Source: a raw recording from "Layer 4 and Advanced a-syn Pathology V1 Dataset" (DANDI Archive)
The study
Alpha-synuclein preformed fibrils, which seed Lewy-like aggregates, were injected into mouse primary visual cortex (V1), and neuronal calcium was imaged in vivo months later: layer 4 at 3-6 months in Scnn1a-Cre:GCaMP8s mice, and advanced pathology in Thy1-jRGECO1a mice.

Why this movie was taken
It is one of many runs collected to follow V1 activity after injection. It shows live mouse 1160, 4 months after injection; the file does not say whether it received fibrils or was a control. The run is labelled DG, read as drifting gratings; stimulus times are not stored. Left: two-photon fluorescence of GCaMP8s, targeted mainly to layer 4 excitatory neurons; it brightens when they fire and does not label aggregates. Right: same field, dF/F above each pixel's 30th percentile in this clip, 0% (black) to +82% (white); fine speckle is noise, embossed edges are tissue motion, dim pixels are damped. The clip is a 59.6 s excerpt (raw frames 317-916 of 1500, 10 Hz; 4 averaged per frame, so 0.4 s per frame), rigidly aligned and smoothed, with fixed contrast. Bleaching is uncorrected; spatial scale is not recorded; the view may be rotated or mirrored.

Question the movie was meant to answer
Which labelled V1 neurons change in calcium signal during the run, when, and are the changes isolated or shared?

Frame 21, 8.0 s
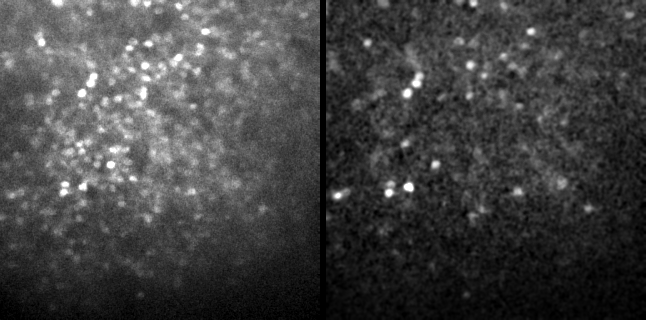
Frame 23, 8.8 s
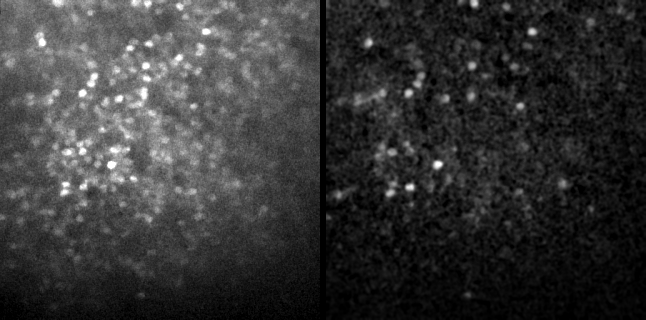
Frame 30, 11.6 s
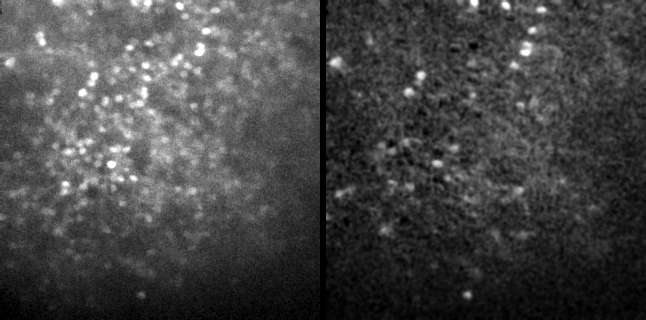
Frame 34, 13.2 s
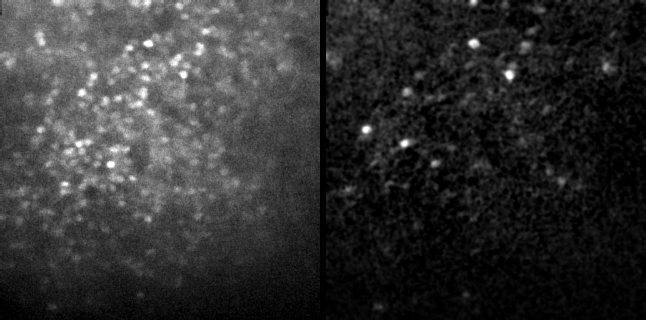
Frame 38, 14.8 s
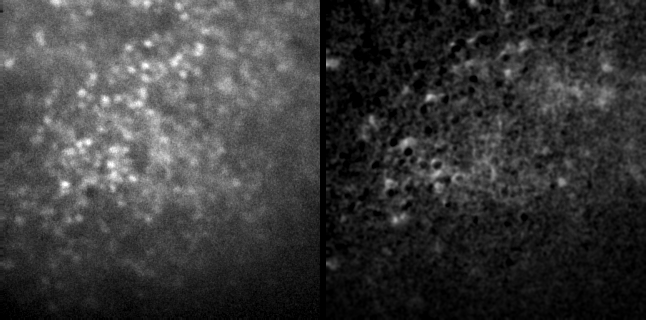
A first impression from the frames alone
A multi-cell ensemble returns after about 32 s, eight periods of the 4 s field rhythm. Seen: the two touching members of the upper cluster are strong at 6.8 s and again at 38.8 s. The set at 8.8 s and the set at 40.8 s share at least five or six somata: the flank cell above the cluster, two cluster cells, one at the lower edge of the dense region and two separated upper cells. The lag is close to 32.0 s. Inference: if each 4 s cycle is one grating trial, 32 s could be eight trials, so the same orientation or direction may have been shown again. Against a fixed eight-trial order, other pairs about 32 s apart (3.2/35.6, 11.6/44.0, 15.2/47.6 s) look different by eye. A shuffled order or a spontaneously recurring ensemble therefore remains possible. The match could allow partial recovery of the missing stimulus times.

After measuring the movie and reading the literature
Some visual neurons light up again 32 seconds later
In mouse visual cortex, four or five of the imaged neurons active at one moment were active again 32 seconds later; several other recordings hint at the same delay, perhaps because the moving-stripe pictures repeat every eight 4-second steps, but the evidence is weak once slow drifts are allowed for.

Primary visual cortex neurons prefer particular grating orientations or directions, so showing a grating again should re-activate the same cells. The first reader saw a group from 6.8-8.8 s return at 38.8-40.8 s and suggested a repeated stimulus.

What could not be tested comes first. There is no stimulus log, only 600 of 1500 raw frames are in the clip, and no field could be matched to another run. The cause is therefore inferred.

The return is real but small. Four of 305 cells are shared between the windows after drift removal, where 0.5 is expected, or five against 1.6 without it. Paired frames correlate at 0.26-0.32, against about zero for three control pairs. Two cells, at the lower edge and upper flank, give compact matching transients. Against this, a prominent upper-right cell does not return, and the cluster cells stay bright for seconds or light up at other times. Slow changes help the match: 0-14 s and 33-43 s look alike overall, and sharpness steps down at 14.8 s.

Beyond the chosen pair, a narrow 32-s peak appears in five of six movies, and 28 of 36 trial pairs eight apart resemble each other more than neighbouring lags do. The exception among movies lacks the 4-s rhythm. The strictest test, which shuffles trials before removing drift, weakens this: pooled p is 0.013-0.12 depending on detrending, the original movie alone is not significant (p 0.11-0.53), and only one of five others is, under two of five detrendings. Lags of 16 and 20 s were as strong in an earlier test, and 20 s does not fit a simple eight-step cycle. An earlier p of 0.003 came from a lenient null.

My leading account, at about 55%, is an eight-condition cycle of 4-s trials. Seen: the 4-s rhythm and a weak 32-s recurrence. Untested: that these are eight grating directions in fixed order. Shuffled blocks, or slow state and focus changes, remain open.

Could processing have made it? Averaging four raw frames gives 0.4 s steps and cannot create a 32-s lag; frames are not duplicated; and the 4-s signal scales with tissue brightness, so it is not screen light. Excerpting matters more: 59.6 s holds only six or seven pairs at this lag, so chance patterns are a real risk. Baseline drift and high-pass rebound alter the lag curve.

Repeated gratings re-activating tuned V1 units is established; the nearest opened paper uses eight directions. Nothing here bears on alpha-synuclein. What is left as new is only the possibility of recovering a missing stimulus schedule.

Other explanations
1) Repeated stimulus in shuffled blocks, or a different cycle, with the reader's match one coincidence of order (about 20%). For: 16 and 20 s lags are also raised; individual lag-8 pairs range from about -0.1 to 0.45 by trial phase. Against: 28 of 36 lag-8 pairs exceed neighbouring lags.
2) Slow brain-state or focus change as the main cause (about 15%; it contributes in any case). For: broad similarity blocks, sharpness step at 14.8 s, plateau cells; the 32-s effect is only borderline when the null includes drift removal. Against: the peak is narrow and stays after high-pass filtering and shift regression.
3) Spontaneous ensemble unrelated to the stimulus (about 7%). For: no stimulus log. Against: a similar lag in other mice.
4) Spliced frames, screen light or analysis artefact (about 3%). Against: frame differences never near zero (minimum 7.6); 4-s amplitude scales with baseline (r 0.98, intercept near zero), so it is not added light.
Alpha-synuclein effect: not testable, injection status unknown.

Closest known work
Nearest: PMC3779894 (opened). V1 axons imaged with eight grating directions in 45-degree steps, 10-20 repeats, 4 s blank + 4 s grating; tuned units respond on repeats. Same: repeated gratings re-activate the same units. Differs: axons, 8-s trials, known stimuli. Left as new here: only a possible 32-s schedule inferred without a log.
PMC7092962 (opened): V1 incl. layer 4; nearly all deep layer 2/3 and layer 4 cells respond to gratings; 16 directions, 6.5 s + 13 s blank.
PMC8376248 (opened): V1 layer 2/3 ensembles return over weeks, evoked and spontaneous; one orientation, jittered timing.
PMC9981605 (opened): random vs rotating grating sequences in V1, at 4 Hz.
PMC8643497 (opened): fibril-seeded mice, somatosensory layer 2/3, hyperactivity and whisking synchrony; no grating recurrence.
PMC11785254 (opened): fibril-seeded rodents, phosphoproteomics; no relevant visual passage found.

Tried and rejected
- Per-cell circular shift (the reader's proposed null): it keeps each cell's autocorrelation and so reproduces the 32-s peak.
- Permuting trials or blocks after filtering: too lenient; superseded by permuting before filtering.
- Cell matching with 16239012 to test a common order across runs: fields do not match (overlap correlation 0.07).
- Lag 16 s as opposite direction: depends on filter.
- Implants: the strongest gave contrast 0.09 +/- 0.10 in one clip and weaker ones less, so a single-clip null is weak evidence. The 4-s rhythm is the case the eye can see and the spectrum finds.
- Full 1500 raw frames and stimulus log not available.

